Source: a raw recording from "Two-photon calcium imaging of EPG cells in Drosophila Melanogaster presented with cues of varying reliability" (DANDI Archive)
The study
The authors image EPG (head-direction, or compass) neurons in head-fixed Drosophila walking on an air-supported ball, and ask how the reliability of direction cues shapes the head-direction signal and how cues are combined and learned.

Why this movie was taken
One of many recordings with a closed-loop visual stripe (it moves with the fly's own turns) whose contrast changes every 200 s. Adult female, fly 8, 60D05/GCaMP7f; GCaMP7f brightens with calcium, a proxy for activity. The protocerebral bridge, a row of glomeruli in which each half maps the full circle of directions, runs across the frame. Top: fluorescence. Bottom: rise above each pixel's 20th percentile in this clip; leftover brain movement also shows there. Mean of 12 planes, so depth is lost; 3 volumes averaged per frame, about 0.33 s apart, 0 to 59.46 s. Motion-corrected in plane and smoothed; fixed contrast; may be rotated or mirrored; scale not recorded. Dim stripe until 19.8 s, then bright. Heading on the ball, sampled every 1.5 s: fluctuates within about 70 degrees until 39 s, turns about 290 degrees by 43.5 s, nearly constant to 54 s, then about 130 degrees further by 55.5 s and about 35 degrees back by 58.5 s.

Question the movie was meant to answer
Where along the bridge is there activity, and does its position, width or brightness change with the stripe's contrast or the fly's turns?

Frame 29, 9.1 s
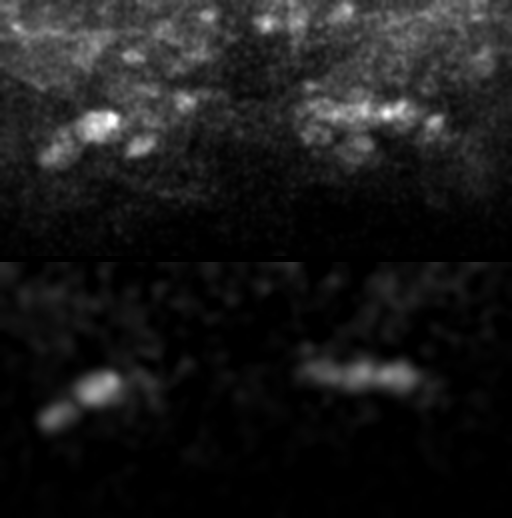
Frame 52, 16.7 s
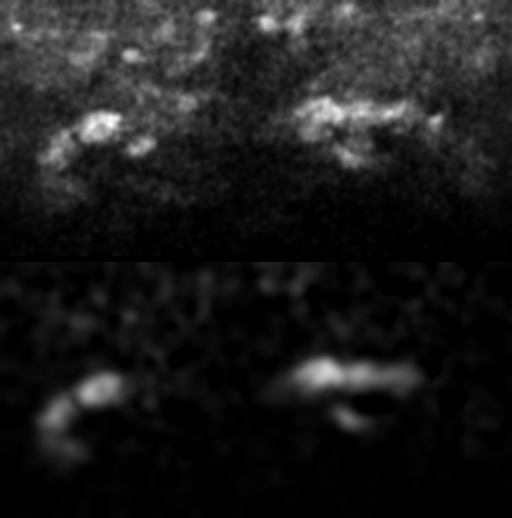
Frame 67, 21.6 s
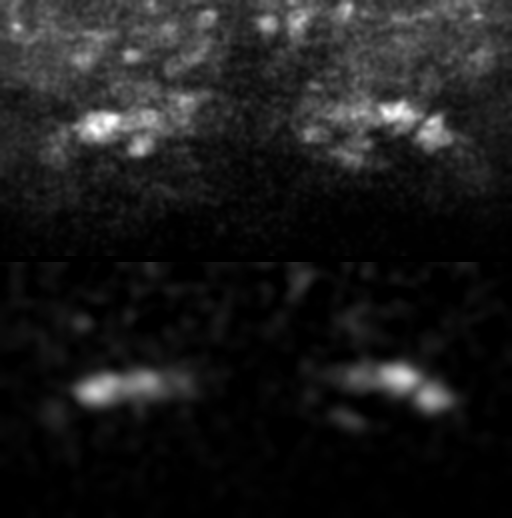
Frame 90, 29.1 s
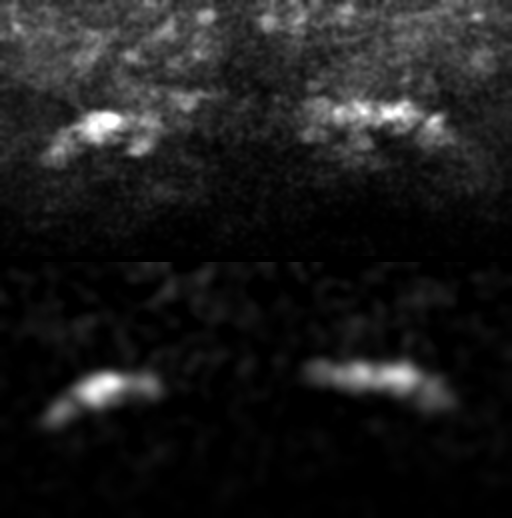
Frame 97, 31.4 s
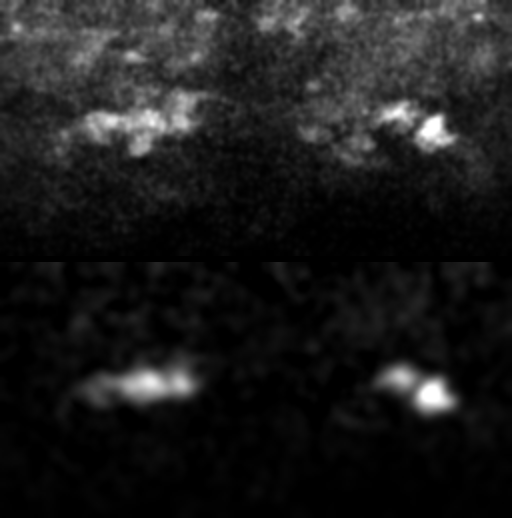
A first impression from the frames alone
Both bumps shift by about 65 degrees as the stripe brightens, without a matching turn. Seen: between 19.3 and 21.6 s the bumps move inward in the first half and laterally in the second. Recorded heading changes by only about 24 degrees between 19.5 and 21.0 s, in the opposite sense. The bump-to-heading offset is then nearly constant until 39 s, after scattering widely under the dim stripe. Established: plastic ring-neuron inputs can pull the bump to a stored offset from a visual cue. Inference: the clearer stripe re-anchors a compass that had slipped. Caveats: this is one transition, the first step began almost as the contrast changed, and a second fly in this protocol had a steady offset under both contrasts.

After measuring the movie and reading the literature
One fly's compass stops drifting when stripe brightens
In one fly the internal compass slid steadily away from heading while the guiding stripe was dim, then shifted by about 55 to 75 degrees within about three seconds of the stripe brightening and stayed locked to heading, but neither of the two other flies tested at the same kind of switch showed the same full sequence.

What could not be tested comes first. One dim-to-bright step of this fly is available, the previous bright block is outside the clip, and stripe position is not supplied. Cause and memory are therefore inferences. Across the three dim-to-bright movies, the full sequence (jump at the step, then a steadier held offset) occurs in 1 of 3.

EPG neurons carry the fly's compass as a bump of activity, repeated in each half of the protocerebral bridge; its offset from heading stays fixed when a landmark anchors it. The first reader saw both bumps move about 65 degrees as the stripe brightened, with no matching turn.

In this movie the observation holds. The decoded bump follows recorded turns (r=0.977, slope 1.02). Between frames 60 and 67 it moves 64 degrees while heading changes 24 degrees in the sense that should move it the other way. The 65 degrees starts at the trough of a wobble; the sustained change is in the offset, from 18 to 73 degrees. The best-fitting break lies between the 19.5 and 21 s samples, with a 73 degree jump. The offset then holds, SD 13.5 degrees to the end, through two large turns. Both halves agree and motion is negligible, so projection, averaging or movement is an unlikely source.

One description needs changing. Under the dim stripe the offset slid one way, at about 4.4 degrees per second with 7 degrees residual, rather than scattering. Turns were still followed.

Drift under a weak cue, corrected by a clear one, is the likeliest reading here, at about 0.65. Several measurements go against making it general. Equal offset changes occur in the first 4.5 s with no contrast change, and the step ranks only second of 32 positions. Fly 10 jumped near its step, but from a steady offset, and drifted back; fly 6 did not jump. Both were less consistent after brightening than before (0.97 to 0.87, 0.98 to 0.92). Fly 12, from darkness to bright, did become consistent; the two darkness-to-dim flies did not lock. Coincidence and an unrecorded stripe jump remain possible.

The source paper already reports steadier offsets with brighter cues and near-dark performance with the dim one. Recovery of the offset when a cue returns after darkness is known in flies (PMC12724720), and resets on cue return in mice. What is left is the timing of one correction at one contrast step, and the directed drift before it. The paper's figures, which could not be viewed, may show such steps.

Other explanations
1. Spontaneous drift reversal coinciding with the step (about 0.2). For: equal changes at 0-4.5 s; rank 2 of 32; no consistent effect in the other two flies. Against: the break falls in the step's interval and a long stable period follows.
2. The displayed stripe was re-indexed at the block change while ball heading ran on, and the bump followed it (about 0.1). For: heading is ball yaw, stripe position is not supplied; fly 10 also jumped. Against: methods say ball yaw continuously drives stripe position; fly 6 did not jump. Not excluded.
3. A real turn hidden between samples (below 0.03): heading is cumulative and the offset stays changed. The transient wobble may be real turns.
4. Ball-tracking slip (below 0.03): untestable here.
5. Projection, averaging, excerpting or decoder (below 0.02 for the shift). Both halves move in the same phase direction, hence in mirror-opposite medial/lateral directions, which depth movement in a 12-plane mean or rigid drift would not give. Averaging 3 volumes blurs timing by 0.33 s only. Excerpting does matter for meaning: it hides the preceding bright block.

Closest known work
Nearest opened: PMC12724720, fly EPG neurons: offset highly variable in darkness, and in most flies the earlier bump-cue offset returns when the cue is shown again after 6 min. Same kind of correction; differs in darkness instead of a dim cue, and compares trials.
PMC12321575 (opened): same data; offset variance per block falls as the cue brightens. Differs: no step-aligned correction found in the text.
PMC10060160: mouse HD network drifts in the dark and 'resets' by continuous rotation when a 90 deg shifted cue reappears, speed examined over about 5 s. Same dynamics, other species.
PMC5440168: fly bump tracks turns in darkness with slow drift; no cue return.
PMC9729112: offset stability and dopamine; no contrast step.
Left as new: only the timing at one dim-to-bright step, and the near-linear drift before it. Seelig & Jayaraman 2015 and Fisher 2019 and Kim 2019 could not be opened; leads only.

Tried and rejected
Lag scan -0.9 to +0.9 s: tracking is best near 0, so the step is not a timing error. Brain motion, duplicate frames, saturation rejected. A quadratic drift fits worse. 'Scatter' under the dim stripe replaced by directed drift. A general dim-to-bright jump-and-hold rejected: 1 of 3. General steadying by the bright stripe rejected for these clips: 1 of 3 dim-to-bright flies steadier. Bump amplitude 1.50 against 1.56, no clear change; active ROIs 4.7 to 4.0, not tested further. Fly 3 is decoded too poorly for conclusions; fly 4's 276 deg 'break' at 24.75 s occurs in fast turning with heading sampled at 1.5 s and may be an unwrapping error.

